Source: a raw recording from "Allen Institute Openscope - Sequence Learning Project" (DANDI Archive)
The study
Head-fixed mice passively watch three 2 s greyscale natural movie clips (A, B, C) while two-photon imaging covers four visual cortical areas at two depths each. Random-order sessions come before and after training on a fixed A-B-C sequence. The collection was made to ask whether cortical neurons come to predict a learned sequence, and whether this is common to several areas.

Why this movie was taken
It is one excerpt of many, not chosen for its content, from a random-order session with 3 earlier training sessions on record. Awake female mouse 687158 (132 days; Cux2-CreERT2;Camk2a-tTA;Ai93), 13 min in; anteromedial visual cortex (AM), 246 µm deep. GCaMP6f in upper-layer excitatory neurons brightens when a cell fires. Left: fluorescence. Right: dF/F against each pixel's clip median, 0% black to +39% white; flickering speckle is noise. 142 frames, 0-59.32 s, about 0.42 s apart, each averaging 4 raw frames, smoothed; 1.21 µm pixels. Running speed 0 throughout. Onsets (s): grey -1.2, C 0.8, A 2.8, grey 4.8, A 6.8, B 8.8, B 10.8, A 12.8, C 14.8, A 16.8, C 18.8, grey 20.8, A 22.8, C 24.8, grey 26.8, C 28.8, B 30.8, B 32.8, A 34.9, grey 36.9, B 38.9, A 40.9, C 42.9, A 44.9, C 46.9, grey 48.9, A 50.9, A 52.9, B 54.9, B 56.9, A 58.9.

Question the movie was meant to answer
Which parts of the field, if any, change in brightness, when, and is there any relation to the clips or grey screen?

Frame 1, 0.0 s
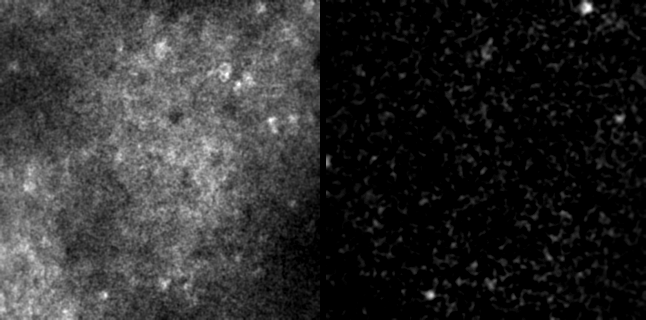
The tissue is layer 2/3 of AM, a higher visual area, where excitatory neurons carry GCaMP6f. Spiking opens voltage-gated calcium channels, calcium binds the sensor, and the cell brightens within a few hundred milliseconds, then fades more slowly as calcium is pumped out. A soma that stays bright may therefore have fired a moment earlier. In fluorescence, a few somata stand out, one as a ring because the sensor is largely excluded from the nucleus. The diffuse glow between them is probably mostly neuropil, the mixed dendrites and axons of many cells, and the small dark gaps are probably unlabelled cell bodies or vessels cut across.

The recording asks whether particular cells respond to clips A, B or C, to grey, or to none of them. Clip order is random here, so a sequence learned in training could show up only as a leftover expectation.

Now, 1.2 s into grey and before clip C, activity is sparse. Only a few compact spots, about the size of a soma or smaller, exceed their own medians, the strongest near one corner of the field, while the closely viewed region shows mainly noise. These cells may be firing spontaneously, responding to grey onset, or still decaying from the preceding stimulus; one frame cannot separate these.

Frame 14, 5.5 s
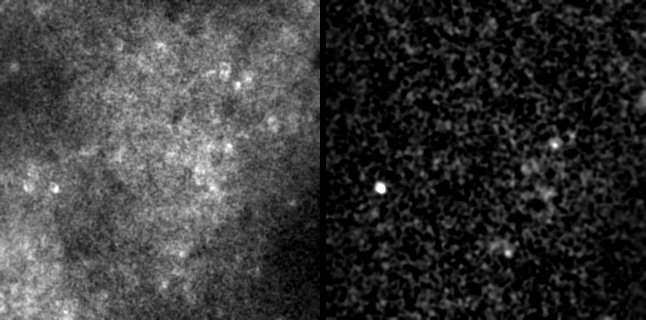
AM is firing sparsely: different layer 2/3 cells light up one or a few at a time, with no shared response to a clip. One soma flares right at C onset. Visual drive needs tens of milliseconds to reach cortex, and the sensor rises later still, so it may have fired during grey. It has faded by 1.3 s, when a second soma, about 250 µm away in the brighter corner patch, peaks 0.5 s into C and then fades too. The rest of C looks quiet, with one cell bright near its end.

Late in A comes the strongest event so far: at 4.2 s, 1.4 s into the clip, a soma in a dim part of the field rises about 90% above its median. At 4.6 s it is half that, while a second soma saturates and several scattered cells are raised. By 5.5 s, 0.7 s into grey, these have dimmed while others glow, including one beside a cell active at 4.6 s and one at or next to the C-onset soma. These could be grey-onset, offset or spontaneous responses. The faint haze around some of them may be neuropil.

The small spot near the field's edge seen at 0.0 s in grey brightens again at 2.9 and 3.8 s in A, which argues against a purely grey-driven cell. Single presentations cannot show clip preference.

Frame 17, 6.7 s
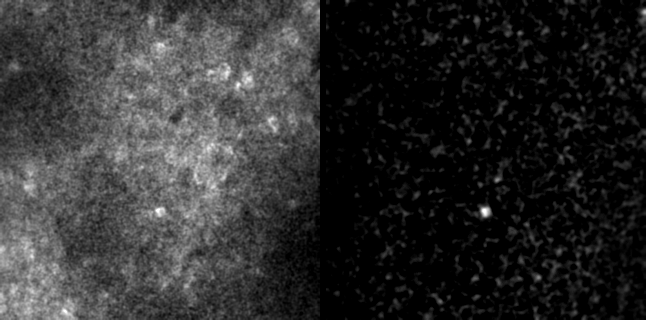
AM keeps firing sparsely through the rest of grey, with activity passing from one layer 2/3 cell to another within a loose set of about eight raised sites at 5.5 and 5.9 s. The soma brightest at 5.5 s has dropped to about a third of its peak by 5.9 s, the quick fall expected of GCaMP6f after a brief burst. A site in the middle of the field, only faintly raised at 5.5 s, peaks at 5.9 s and is lost by 6.3 s. A third soma then flares at 6.3 s, 1.5 s into grey, and is smaller but still clear at 6.7 s, so its calcium is probably being cleared after a larger burst.

These staggered peaks do not look like one shared response to grey onset. Spontaneous firing or varied delayed responses both fit, and the late cell could even reflect anticipation, though a single pass cannot test that. A has not yet started, so it did not drive these cells.

The wider field also falls, from about 1.7% above its median brightness at 6.3 s to 1% below at 6.7 s. The field's fine structure does not change with it, so quieter neuropil is more likely than a change of focus.

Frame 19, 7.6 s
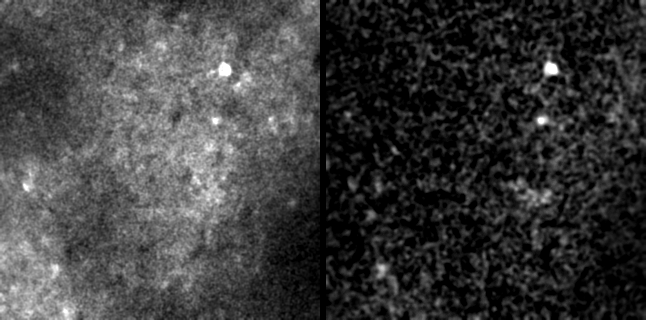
With A now on screen, AM fires in two quick steps rather than all together. Two layer 2/3 somata in the brighter corner patch flare at 7.2 s, about 0.4 s into A, late enough for visual drive plus the sensor's rise. By 7.6 s one has fallen to little more than half its peak and the other to about a third, as after brief bursts, while two different somata elsewhere light up strongly. The late-grey cell, still clear at 6.7 s, is gone by 7.2 s.

Different cells may be following different moments of A, since a movie's content keeps changing, but chance spontaneous firing also fits; later A presentations will test this.

A diffuse patch also brightens at 7.6 s, probably neuropil or an out-of-focus cell. The wider field rises from 1% below its median brightness at 6.7 s to about 4% above at 7.6 s, as more sites become active. The tissue's fine structure does not change, so this is probably neuropil activity, perhaps from input driven by A, rather than a change of focus.

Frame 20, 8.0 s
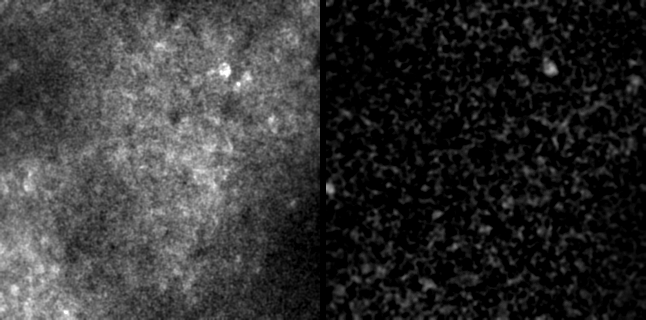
AM falls quieter 1.2 s into A, as the two layer 2/3 cells that fired at 7.6 s clear their calcium. The stronger one still sits above its median, but its soma shows again as a ring around a dimmer nucleus, while the weaker one has already dropped to background. That difference fits a larger burst, or slightly later spikes, in the stronger cell. No other cell flares comparably; a small spot at the opposite edge of the field is newly raised, but it is cut by the border and cannot be identified as a soma.

The diffuse patch has also vanished, so whatever produced it was brief: synchronous neuropil input or an out-of-focus cell. The wider field has eased from about 4% to 1% above its median brightness although A is still playing, which weakens the earlier idea that sustained drive from A had lifted it. A passing input at one moment of A or a fluctuation in brain state remains possible.

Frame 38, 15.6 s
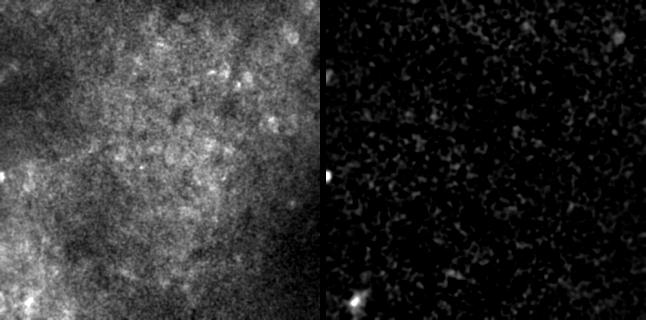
AM stays quiet through the first B, then fires in both the second B and the third A, with different layer 2/3 cells taking turns. In the second B a mid-field soma saturates at 11.4 s, 0.6 s into the clip; corner-patch cells light at 12.2 s; and another mid-field soma saturates at 12.6 s, near its end. The last fades through 13.0 s, so its glow early in A is left over from B. The first B showed nothing comparable, so B does not reliably recruit these cells.

In A about six scattered sites rise at 13.5 s, 0.7 s in. At 14.3 s, 1.5 s in, two corner-patch somata flare strongly while a few sites glow weakly. One of the weak ones is the soma that fired so strongly at 4.2 s, at nearly the same point of the first A. It stayed silent in the second A, and the corner pair did not fire at that point of the first, so one cell may recur in A, but chance remains possible.

By 15.6 s, 0.8 s into C, one of the corner pair has cleared its calcium. A soma at or just beside the other is bright, with a haze that is probably its processes or neuropil. Another source, cut by the field's edge, is also strong. These could be responses to C or spontaneous bursts.

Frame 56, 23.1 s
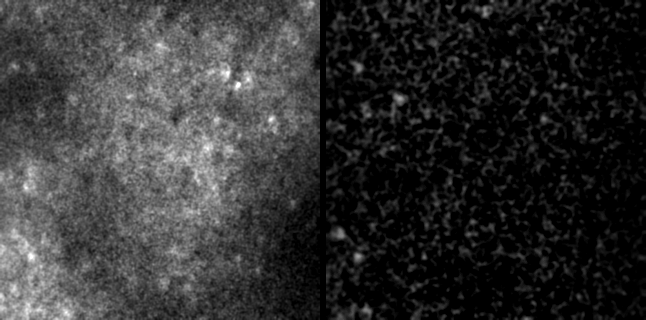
AM stays in its sparse mode, but one layer 2/3 soma now returns strongly in A. The edge-cut source and the corner soma stay bright or fire again through 16.4 s, late in C, and fade by A onset. At 18.1 s, 1.3 s into A, two somata outside the corner patch flare. One is the soma that fired 1.4 s into the first A and weakly 1.5 s into the third, so it has fired late in three of four A presentations, missing the second. The strong corner pair of 14.3 s does not return to that level, so most cells do not repeat. The wider field lifts modestly, probably from neuropil input.

The recurring soma stays near its peak at 18.5 s and falls to a quarter of it by 19.4 s. It then rises again at 19.8 s, 1 s into C, a second burst that A's images cannot directly have driven. Its partner is lost by 18.9 s.

Two corner somata are active late in C, at 20.6 s; one fades at once, while the other outlasts grey onset and is raised again at 22.3 s, when an edge-cut source fires in unchanged grey. At 23.1 s, 0.3 s into A, the recurring soma is weakly raised, earlier in the clip than before. Its late-A timing is suggestive, but it was noticed among many cells and chance remains possible.

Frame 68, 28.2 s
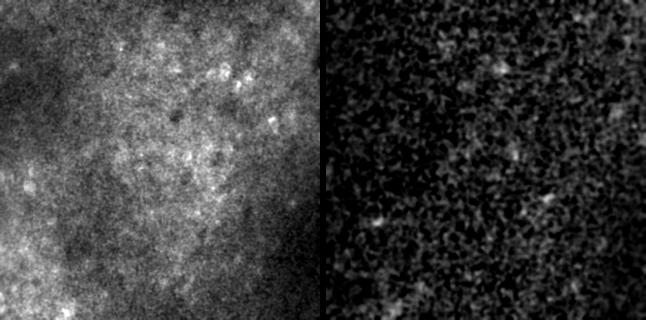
AM keeps handing activity between layer 2/3 cells, and the soma that recurs in A does so again. Weakly raised at 23.1 s, it dims, climbs 1.2 s into A and peaks at 24.4 s, 1.6 s in, nearly doubling its brightness. It falls by C onset, then rises again to a smaller peak at 25.7 s, 0.9 s into C. The dip between peaks implies a second burst rather than slow clearance. It has now fired late in four of five A presentations and about 1 s into the following C after the two strongest recent ones. An A preference with after-firing fits; so does a spell of high excitability, as it also fires in C. In V1, repeated movie clips evoke brief episodes at fixed times with variable strength (PMC8397750). A corner-patch soma peaks at 25.2 s, 0.4 s into C.

At 26.1 s two more somata flare, and by 26.5 s two edge-cut sources are strong. At 27.3 s, 0.5 s into grey, three scattered somata light up together, one trailing a thin streak that is probably a dendrite. One of them had fired in C at 26.1 s, so a shared grey-onset response is uncertain.

By 28.2 s all three have faded, and the wider field is about 4% above its median with only weak spots. At 6.7 s in grey it dipped, so the diffuse signal, probably neuropil, does not consistently follow grey.

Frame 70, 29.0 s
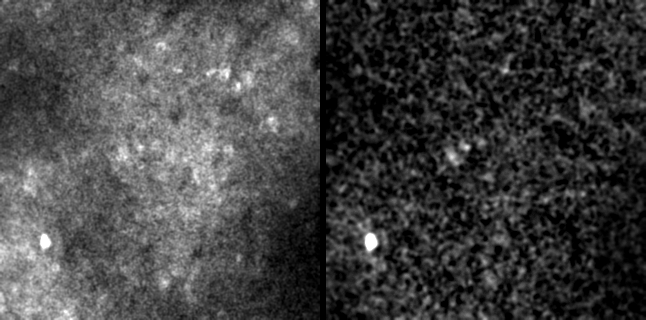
One layer 2/3 cell fires hard around the switch from grey to C. At 28.6 s its soma, in the brighter corner patch, is at baseline, but by 29.0 s, 0.2 s into C, it is the strongest source in the field. Its ring is lost because the display saturates, as a large burst of spikes would produce. A fast onset response to C is just possible, but spikes late in grey, spontaneous or anticipatory, fit equally well, since frame averaging blurs the timing. The same soma was raised at 0.8 s and peaked at 1.3 s, early in the first C, the only other C so far to follow grey. It stayed quiet early in the two C presentations that followed A. That hints at a response to C arriving after a blank screen, but it rests on two passes. The soma that flared at C onset at 0.8 s is a different cell, far away.

A small mid-field cluster, probably neighbouring cells or a soma with its process, rises by 28.6 s and persists more softly at 29.0 s. It began in grey, so C did not start it.

The wider field eases at 28.6 s and by 29.0 s stands almost 6% above its median, higher than at any earlier moment. The fine structure is preserved at 28.6 s; at 29.0 s a slight shift cannot be excluded, though neuropil activity accompanying the firing is the simpler reading.

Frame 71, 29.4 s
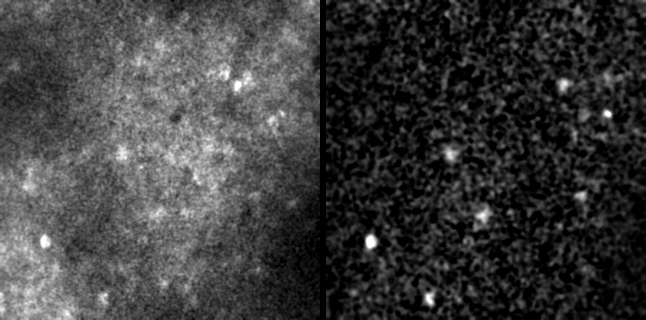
AM now fires more together than at most moments so far: 0.6 s into C, about six separate layer 2/3 sites, mostly soma-sized, are raised, most of them having jumped within one 0.4 s step. They lie far apart, in and beyond the brighter corner patch. The tissue between them stays bright but does not lift further, so these are probably individual cells firing rather than a field-wide neuropil change. The delay suits visual drive plus the sensor's rise, making a response to early C plausible. However, at least two of them fired earlier under other stimuli: the small spot near the field's edge, seen in grey and A, and the soma that flared late in grey at 6.3 s. At a similar point the first C showed one bright soma, and the third, at 19.4 s, mainly fading remnants, so C does not reliably recruit such a group; a spontaneous network event also fits.

The cell that flared at C onset, which also lit early in the first C, remains very bright, only slightly below its peak, so it has probably kept spiking. In the mid-field cluster, one source persists while its neighbour fades, favouring separate cells over a soma with its process.

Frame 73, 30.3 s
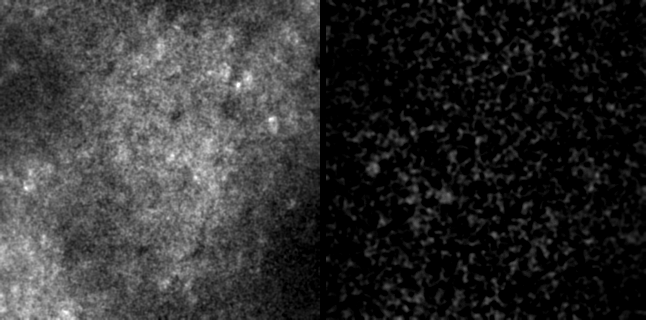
The group of AM cells that fired early in C stops together, and layer 2/3 goes quiet while C is still playing. By 29.9 s, 1.1 s into C, the scattered sites have dropped to between a quarter and a half of their peaks, and the saturated soma to under half; by 30.3 s all are at baseline. Such brief signals fit a short shared episode of firing followed by rapid calcium clearance. The falls run in parallel over two steps, at a pace GCaMP6f can follow, so nothing beyond the end of spiking is needed to explain them.

A weak mid-field spot at 29.9 s is gone by 30.3 s, when only two faint, roughly soma-sized patches stand out. The wider field also sinks, from about 3.5% above its median brightness to its median, again without a stimulus change, so C does not hold the diffuse signal up. It falls with the cells, which suggests quieter neuropil as the network episode ends.

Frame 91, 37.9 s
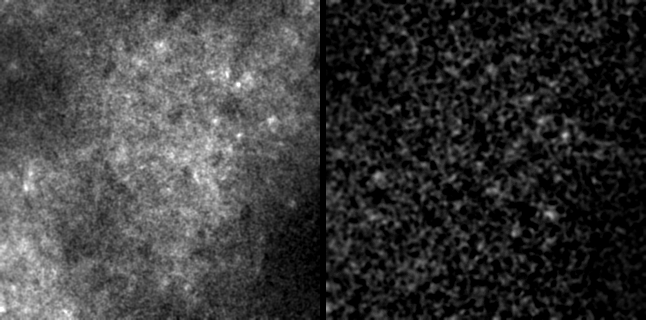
AM again recruits scattered groups of layer 2/3 cells. Three sites flare late in C, at 30.7 s, one of them the spot near the field's edge seen in grey and A. At 31.6 s, 0.8 s into B, about five sites rise, two in or beside the corner patch. That timing allows a visual response, but the first B was quiet and the second lit mainly single cells, so a spontaneous network event also fits.

From 32.0 s one soma saturates, at first with a bright process that is probably a dendrite. It holds a plateau to 33.7 s, across the switch between the two B presentations, dims by 34.5 s, then rises again as A begins at 34.9 s before leaving a trace at 35.3 s. Clearance alone cannot do this, so the cell kept spiking for well over a second and fired again.

Several other sites are raised at A onset, too early to be driven by A. Later A is sparse, with one small strong source at 36.6 s, 1.7 s in. The soma that fired late in four of the first five A presentations stays silent, which weakens its link to A.

At 37.4 s, in grey, one small source flares; by 37.9 s the field is over 3% above its median with only faint spots, as at 28.2 s. Neuropil activity fits best.

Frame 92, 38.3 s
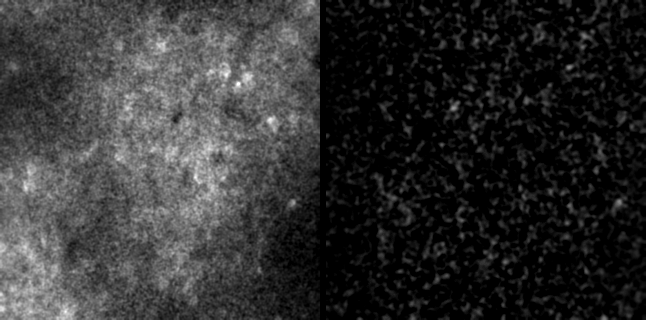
Layer 2/3 of AM settles back to near silence 1.4 s into grey. The broad lift at 37.9 s lasted no more than a moment: the field has sunk from over 3% above its median brightness to its median while grey is unchanged, so grey does not sustain it. The few weak spots have faded too, and only one small source near the field's edge is now modestly raised. It may be a cell or process firing spontaneously, since nothing on screen changed.

The tissue itself looks much the same. One dark gap near the middle of the field, probably an unlabelled soma, nucleus or vessel, stands out more sharply, but other gaps and the field's fine structure keep their contrast, and two small bright points that vanish could simply be sources that stopped firing. A slight axial shift would be expected to change the tissue's fine structure as a whole, so a passing change in neuropil activity is the better explanation for this lift and fall. In V1, such stimulus-independent neuropil fluctuations are coherent over at least 200 µm (PMC5519560).

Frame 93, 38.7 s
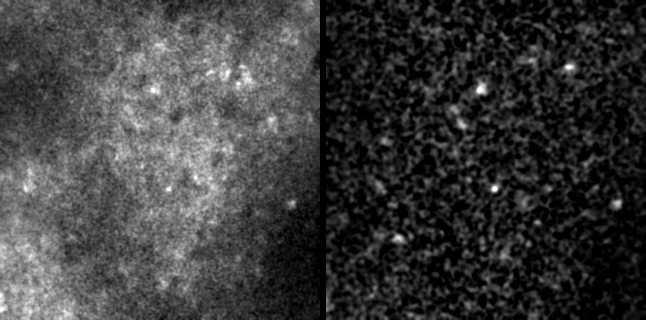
AM leaves its near-silence while grey is still on: at 38.7 s, about 0.2 s before B, several well-separated layer 2/3 sites rise together. The strongest is the source that fired late in A at 36.6 s; others lie far from it, and one sits in the compact cluster of bright somata. Because B has not started, it is unlikely to have driven them. Spontaneous network firing is the simplest explanation. The grey periods here last about 2 s, so anticipation of the next clip's timing is conceivable, but one pass cannot show it: the grey from 4.8 s had its group in the middle, and the grey from 20.8 s showed only three or four sites near its end.

The rise is not fully synchronous. The source near the field's edge was already modestly active at 38.3 s and grows, and one in the compact cluster was also faintly raised.

The wider field rises with the group, from its median to about 4% above, as neuropil would if many cells and their inputs became active together. The smallest, sharpest spot could be a process or part of a soma, so not every site is certainly a firing cell.

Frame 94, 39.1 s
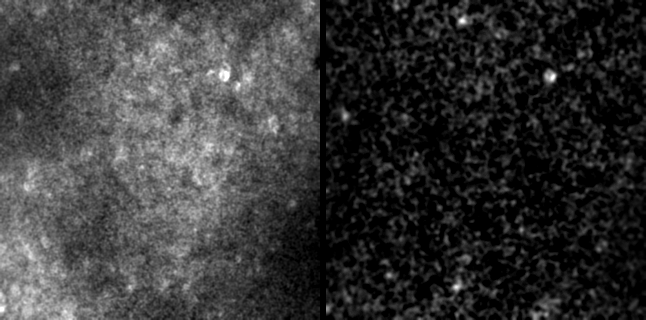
The group of AM cells that rose late in grey stops together as B begins, and a different layer 2/3 soma takes over. By 39.1 s, 0.2 s into B, the sites from 38.7 s have fallen to under half their peaks, several to near baseline, as GCaMP6f allows after brief firing. The wider field has eased too, but stays about 2% above its median.

The newly active cell sits in the compact cluster of bright somata, about 25 µm from the source there at 38.7 s. Its brightness is uneven around a slightly dimmer centre, as expected of a soma with little sensor in its nucleus, so this is a convincing firing cell. It is probably the same ring-shaped soma that flared in A at 7.6 s, so it is not driven by B alone. Its spikes now could be a fast response to B onset or could have begun late in grey; frame averaging cannot separate these. A few weaker, scattered spots are also raised, but B has not yet recruited a broad group.

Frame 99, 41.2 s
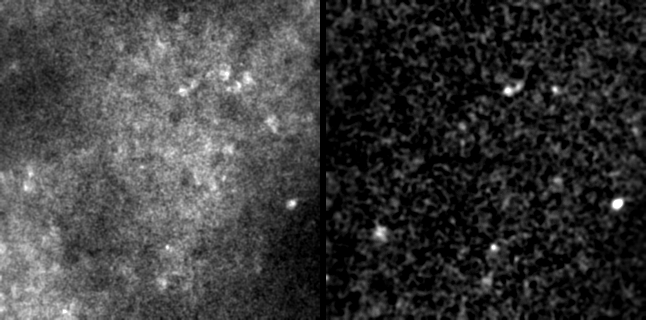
Two layer 2/3 groups fire in turn, with a silence between them. The ring-shaped soma active at 39.1 s is gone by 39.5 s, suggesting one brief burst at B onset, while a few other sites rise. At 40.0 s, 1.1 s into B, two somata saturate, one with thin streaks at its sides that are probably dendrites, while several edge-cut sources also brighten. The streaked soma is the one that flared at C onset at 0.8 s, so it is not specific to B. By 40.4 s both have fallen steeply, as brief bursts allow, only edge-cut sources keep a trace, and the field returns to its median brightness.

AM remains quiet to the end of B. At 41.2 s, 0.3 s into A, a soma near the field's edge flares strongly; it is the source that glowed late in the preceding grey, at 38.3-38.7 s. A curved source beside the compact cluster, perhaps a soma with its process, joins scattered weaker sites.

This suits a fast response to A, but the edge soma's firing in grey shows that it does not need A, and chance remains possible. The mid-B group recalls that at 31.6 s, but its two strongest members took no part then, and other B presentations did not show one at this point.

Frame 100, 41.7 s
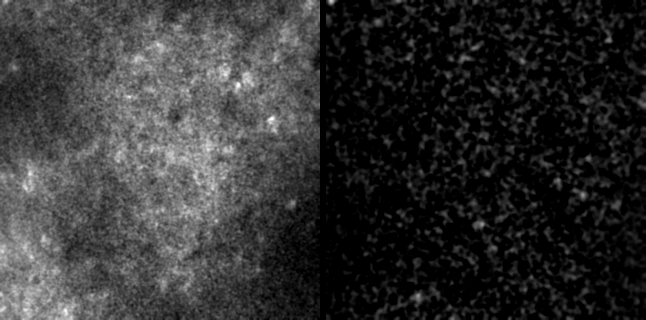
The AM cells that lit early in A have gone silent while A is still playing. By 41.7 s, 0.8 s into the clip, the saturated edge soma, the curved source beside the compact cluster and the scattered weaker sites are all back near their medians, and no other layer 2/3 cell clearly takes over. That fits a brief burst near A onset with no sustained firing. At this same point in the A presentation that began at 6.8 s, two somata were active, so this moment of A does not reliably recruit cells.

The edge soma has fallen from about two thirds above its median to a tenth above it in one step, a drop GCaMP6f can follow once spiking ends. The wider field falls with the cells, from nearly 4% above its median to its median. The tissue's fine structure is unchanged and the cluster cells stay in view, so calcium clearance and quieter neuropil explain this without brain movement.

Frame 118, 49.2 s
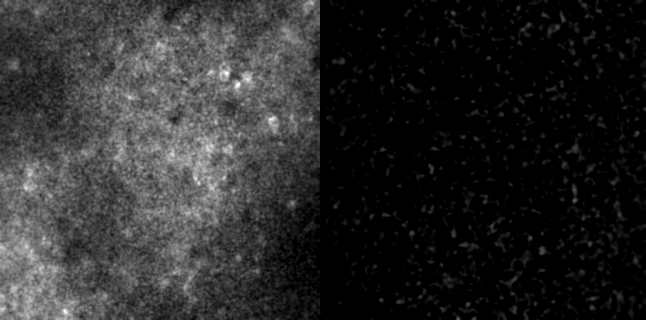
AM returns to brief, changing bursts, then falls nearly silent as grey begins. Three layer 2/3 sources are lit right at C onset, at 42.9 s, two of them saturated. Given visual delay and the sensor's rise, their spikes probably came late in A. One keeps spiking into C, staying saturated through 43.8 s, and at 43.3 s, 0.4 s into C, the ring-shaped soma of the compact cluster flares for one step. By 44.2 s all are lost or faint. The ring soma has now probably fired in A, B and C, so no single clip defines it.

Early in the next A, at 45.4 s, a soma near the field's corner flares, with two neighbouring mid-field sources weaker. Strong early-A firing also occurred at 7.2 and 41.2 s, but in different cells, and this corner soma also fired in B at 12.2 s. At 46.7 s, late in this A, only two weak sites are raised. The soma that fired late in four of the first five A presentations is silent here and in the previous A, so either its response to A has lapsed or the early run was chance.

At 48.0 s, in C, one small, elongated source glows weakly, perhaps a process. By 49.2 s, 0.3 s into grey, no cell stands out and the wider field is about 3% below its median, which fits quiet neuropil; any response to grey may not yet have developed.

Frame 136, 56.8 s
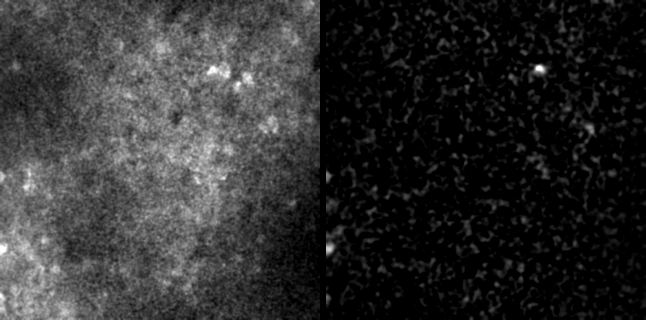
AM stays nearly silent late in grey at 50.5 s, then layer 2/3 cells fire in shifting sets through two A presentations and into B. At 51.7 s, 0.8 s into A, a few widely spaced cells rise as the whole field lifts. At the same point in A the field fell at 41.7 s, so A does not fix this diffuse signal, which is probably neuropil. One corner soma is strongest at 52.2 s and a remnant by 53.0 s.

At 53.9 s, 1.0 s into the repeated A, comes the interval's main event. A soma in the compact cluster fires so strongly that several branching dendrites light up around it, as expected when a large burst invades the tree, and two other somata saturate far away. By 54.3 s the cluster soma has fallen by half and scattered sites are weakly raised. A source near the field's edge, lit at 51.3-51.7 s, fires at 53.9 s and again at 54.7 s. It thus recurs in both A presentations, at different moments, having been quiet in earlier ones.

At 55.5 s, 0.6 s into B, another soma of the cluster is lit; it dims, then is brighter still at 56.8 s, so it probably fired again within this B. A faint mid-field haze appears at 56.0 s and lingers weakly. The second B has not started and did not drive these. An edge-cut source is also strong, close to one lit at 55.5 s but apparently separate.

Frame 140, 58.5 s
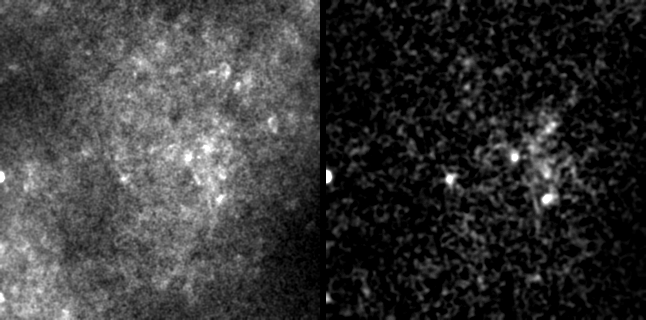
AM moves from brief single-cell bursts to a stronger, localized episode in the second half of the second B. The soma in the compact bright cluster, lit at 56.8 s, fades through 57.2 s and is nearly lost by 57.6 s, as calcium clearance predicts. Another layer 2/3 soma, about 90 µm away, flares at 57.2 s, 0.3 s into B, but is gone one step later.

An edge-cut source then rises by 57.6 s and stays saturated through 58.5 s, so its cell probably keeps spiking. Mid-field, the haze first seen at 56.0 s strengthens at 58.1 s, 1.2 s into B, with a thin streak that is probably a dendrite. By 58.5 s it has spread and two compact sources flare in and beside it, with a third more than 100 µm away. This ordering suggests local neuropil or an out-of-focus cell became active before those cells.

A has not begun, so it drove none of this. The haze also appeared about 1.1 s into the first B, more weakly and without the compact sources, which keeps a response to that part of B possible. Earlier B presentations showed no such episode, so spontaneous firing of the network or of one out-of-focus cell fits too. The wider field lifts modestly with it, as neuropil would.

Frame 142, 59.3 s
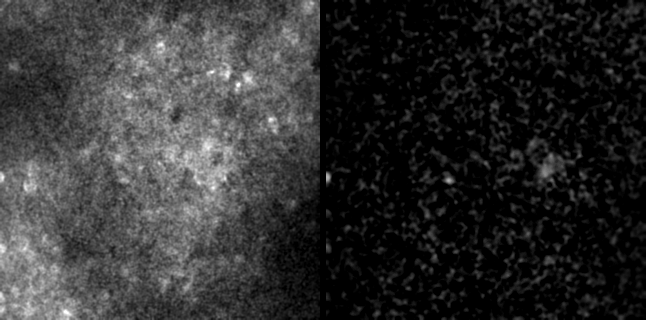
The late-B episode winds down across the switch to A, and no new layer 2/3 cell joins. Its members dim at different rates. At 58.9 s two compact sources have fallen to remnants, while the source farthest from the haze and the edge-cut one stay strong, both fading by 59.3 s. These staggered falls suggest separate cells whose spiking stopped at different times. The mid-field haze outlasts its sharp sources, softening into patches broader than a soma, probably neuropil or defocused cells. The wider field returns to its median brightness without a clear change in the tissue's fine structure, so calcium clearance is enough to explain the losses.

At 59.3 s, 0.4 s into A, no fresh response is evident, unlike at 7.2 s, although a later one would be missed. Across this excerpt, scattered cells fire briefly during every clip and grey. The closest approach to a clip-linked cell is the soma that fired late in four of the first five A presentations, but it also fired in C and was silent in the next five. Spontaneous activity explains much of this, but so few repeats cannot exclude selective or learned responses in individual cells.

